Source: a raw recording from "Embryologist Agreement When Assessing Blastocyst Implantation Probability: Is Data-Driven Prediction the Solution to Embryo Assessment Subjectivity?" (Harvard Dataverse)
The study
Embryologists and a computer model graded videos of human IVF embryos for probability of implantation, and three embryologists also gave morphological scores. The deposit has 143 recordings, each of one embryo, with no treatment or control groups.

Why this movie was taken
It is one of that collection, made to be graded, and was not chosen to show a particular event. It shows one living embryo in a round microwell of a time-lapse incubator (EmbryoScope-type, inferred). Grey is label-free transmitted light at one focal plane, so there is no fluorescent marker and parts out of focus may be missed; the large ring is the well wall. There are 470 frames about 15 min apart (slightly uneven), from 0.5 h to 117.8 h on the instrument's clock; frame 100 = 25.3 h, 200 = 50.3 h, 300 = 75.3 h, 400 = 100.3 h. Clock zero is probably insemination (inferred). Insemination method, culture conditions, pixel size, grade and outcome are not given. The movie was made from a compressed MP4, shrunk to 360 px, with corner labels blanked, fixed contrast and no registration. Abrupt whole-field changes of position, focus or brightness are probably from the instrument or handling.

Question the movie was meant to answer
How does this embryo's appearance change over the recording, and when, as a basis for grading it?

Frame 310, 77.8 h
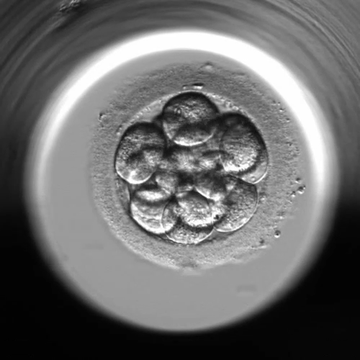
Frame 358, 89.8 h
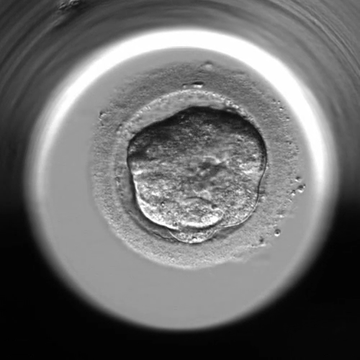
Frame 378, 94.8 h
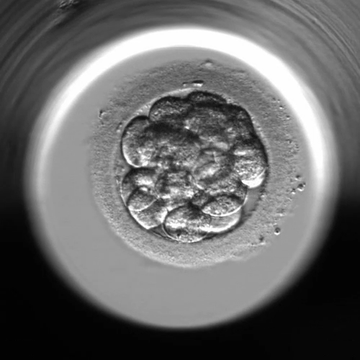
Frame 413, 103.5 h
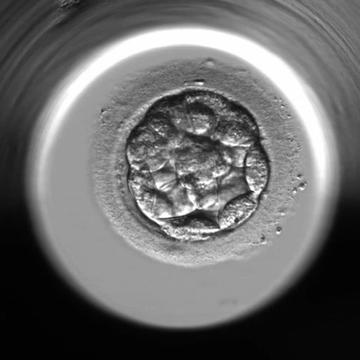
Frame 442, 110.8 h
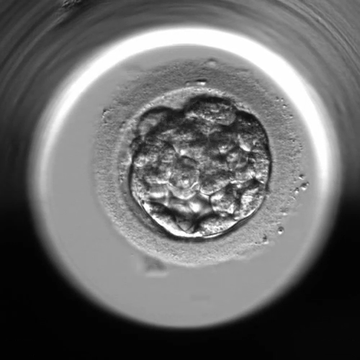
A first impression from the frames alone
Full decompaction of a smooth morula, then recompaction within about 8 h. Frames show a smooth morula with few visible borders at 89.8-90.8 h, a deeply lobed cluster refilling the zona at 94.3-94.8 h, and a smooth morula again at 97.5 h. Notes record one outer cell dividing at 91.0-91.5 h, at the onset. Cortical tension is known to rise in mitosis. Inference: near-synchronous fifth-round divisions undid compaction everywhere, not only in the dividing cells. Alternatives are an embryo-wide drop in actomyosin tension or adhesion, or a stress response. A return before cavitation argues against degeneration.

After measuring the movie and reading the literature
Compacted morula loosens, then compacts again
A four-day-old human embryo whose cells had packed into a nearly smooth ball came apart into visible rounded cells for about five hours, during which a few cells were seen to divide, then packed together again before forming its fluid cavity; such episodes are common in IVF embryos and already described.

What cannot be tested comes first: this movie has one focal plane and no nuclear label, so neither the cause of the loosening nor the state of most cells can be established. The claim kept is narrow: in one embryo, a compacted morula loosened and recompacted once, and four probable divisions were seen at its start or during it, out of an uncounted total expected to be about 16 cells.

Human embryos compact when cells flatten on each other until borders vanish. Here that state was reached at about 89.5 h, lost from about 92.8 h, regained by about 97.5 h, and followed by a cavity at about 100-101.5 h. A border-contrast index fell from 32.6 to 13.0, rose to 27.6 at about 95.5 h and fell to 14.1, against frame noise of 0.8. Fixed debris moved by no more than 0.1 pixel with no step in brightness or sharpness. Compression and a single plane may hide cells, but cannot create a reversible change in the outline. The index is not specific, since it rises again with cavitation, and the outline trace failed on some lobed frames.

Dividing cells round up, which opposes flattening, so divisions are the likeliest cause (about 65%). The top cell's division at 363-365 is clear; those of a bottom cell (374-375) and a left cell (376-377) are fairly clear; a lower-left one (372-373) is weaker. Three results count against this reading. The mass stayed merged for about 1.25 h after the first division. A milder episode in TKSL_1480 (index 17.7, 25.8, 17.0; about 81-87 h) showed no clear division. And most published episodes were not linked to division. A general fall in contractility or adhesion is therefore a serious rival (about 25%). The first reader's statement that loosening spread beyond dividing cells is not shown. Degeneration is unlikely, since a full blastocyst forms.

Whole-embryo loosening was seen in 1 of 3 other movies. SRYH_827 shows one cell rounding out while the rest stays compact, and VMIP_960 cannot be scored. Three embryos say nothing about the deposit's 143.

The deposit record does not mention the event, and the source paper could not be opened. Hur et al. (PMC9883889, opened) found decompaction with recompaction in 168 of 281 morulae, 28.5% of these associated with further division, and called the cause unclear. The present embryo is one further, well-timed example; nothing else is new. Labelled nuclei with focal stacks would tell whether non-dividing cells also let go.

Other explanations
1) Embryo-wide fall in contractility or adhesion, with divisions coincidental: about 25%. For: borders return across the visible plane in about 1 h (371-374); TKSL_1480 loosens without a clear division; most published episodes are not division-linked. Against: divisions at onset and during this episode.
2) Mitosis in some cells loosening interphase neighbours (the first reader's 'not only in the dividing cells'): about 8%. Against: the rest stayed merged for about 1.25 h after the first division (365-370; index 13-14.6). Not excluded, as interphase cells cannot be identified.
3) Stress, degeneration or handling: about 2%. Against: no image step, recompaction, expanded blastocyst. Temperature is unrecorded.
4) Focus, drift or compression artefact: under 1%.

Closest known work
Nearest, opened: PMC9883889, Hur et al. 2023. EmbryoScope, 15-min interval. 168 of 281 human morulae (59.8%) showed decompaction with recompaction; 82.2% of those had one episode; 28.5% of the 168 had it associated with further cell division. Same: phenomenon, method, stage, and the link with division in a minority. Differs: their definition includes single independent blastomeres, they give no per-frame course, and they say it was not predominantly division-associated and that its causes are unclear. What is left as new: only a timed description of one embryo, with no new biological claim.
PMC10772106 (opened in part): full versus partial compaction; returned passages do not describe transient decompaction.
PMC7571684 (opened in part): human fourth-division order and inner cell mass allocation; not decompaction.
PMC8982894 (opened in part): mouse cortical contraction waves pause in mitosis; background.
PMC7423972 (abstract only): surface tension rises with mitotic rounding.

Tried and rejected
Outline solidity by a traced boundary: misses protruding cells at about 365-376, so not the main index. Handling, focus and drift tested and rejected. Border-contrast index: also rises with cavitation and shows small bumps in SRYH_827 and VMIP_960, so read together with the frames. Looked for divisions in the TKSL_1480 episode: none clear, which lowered my confidence in the mitotic cause. The earlier wording 'near-synchronous' was dropped because most cells were not followed. A full cell count and cell-size comparison were not made because cells overlap. Searches for earlier human compaction cinematography and mechanics returned nothing closer.

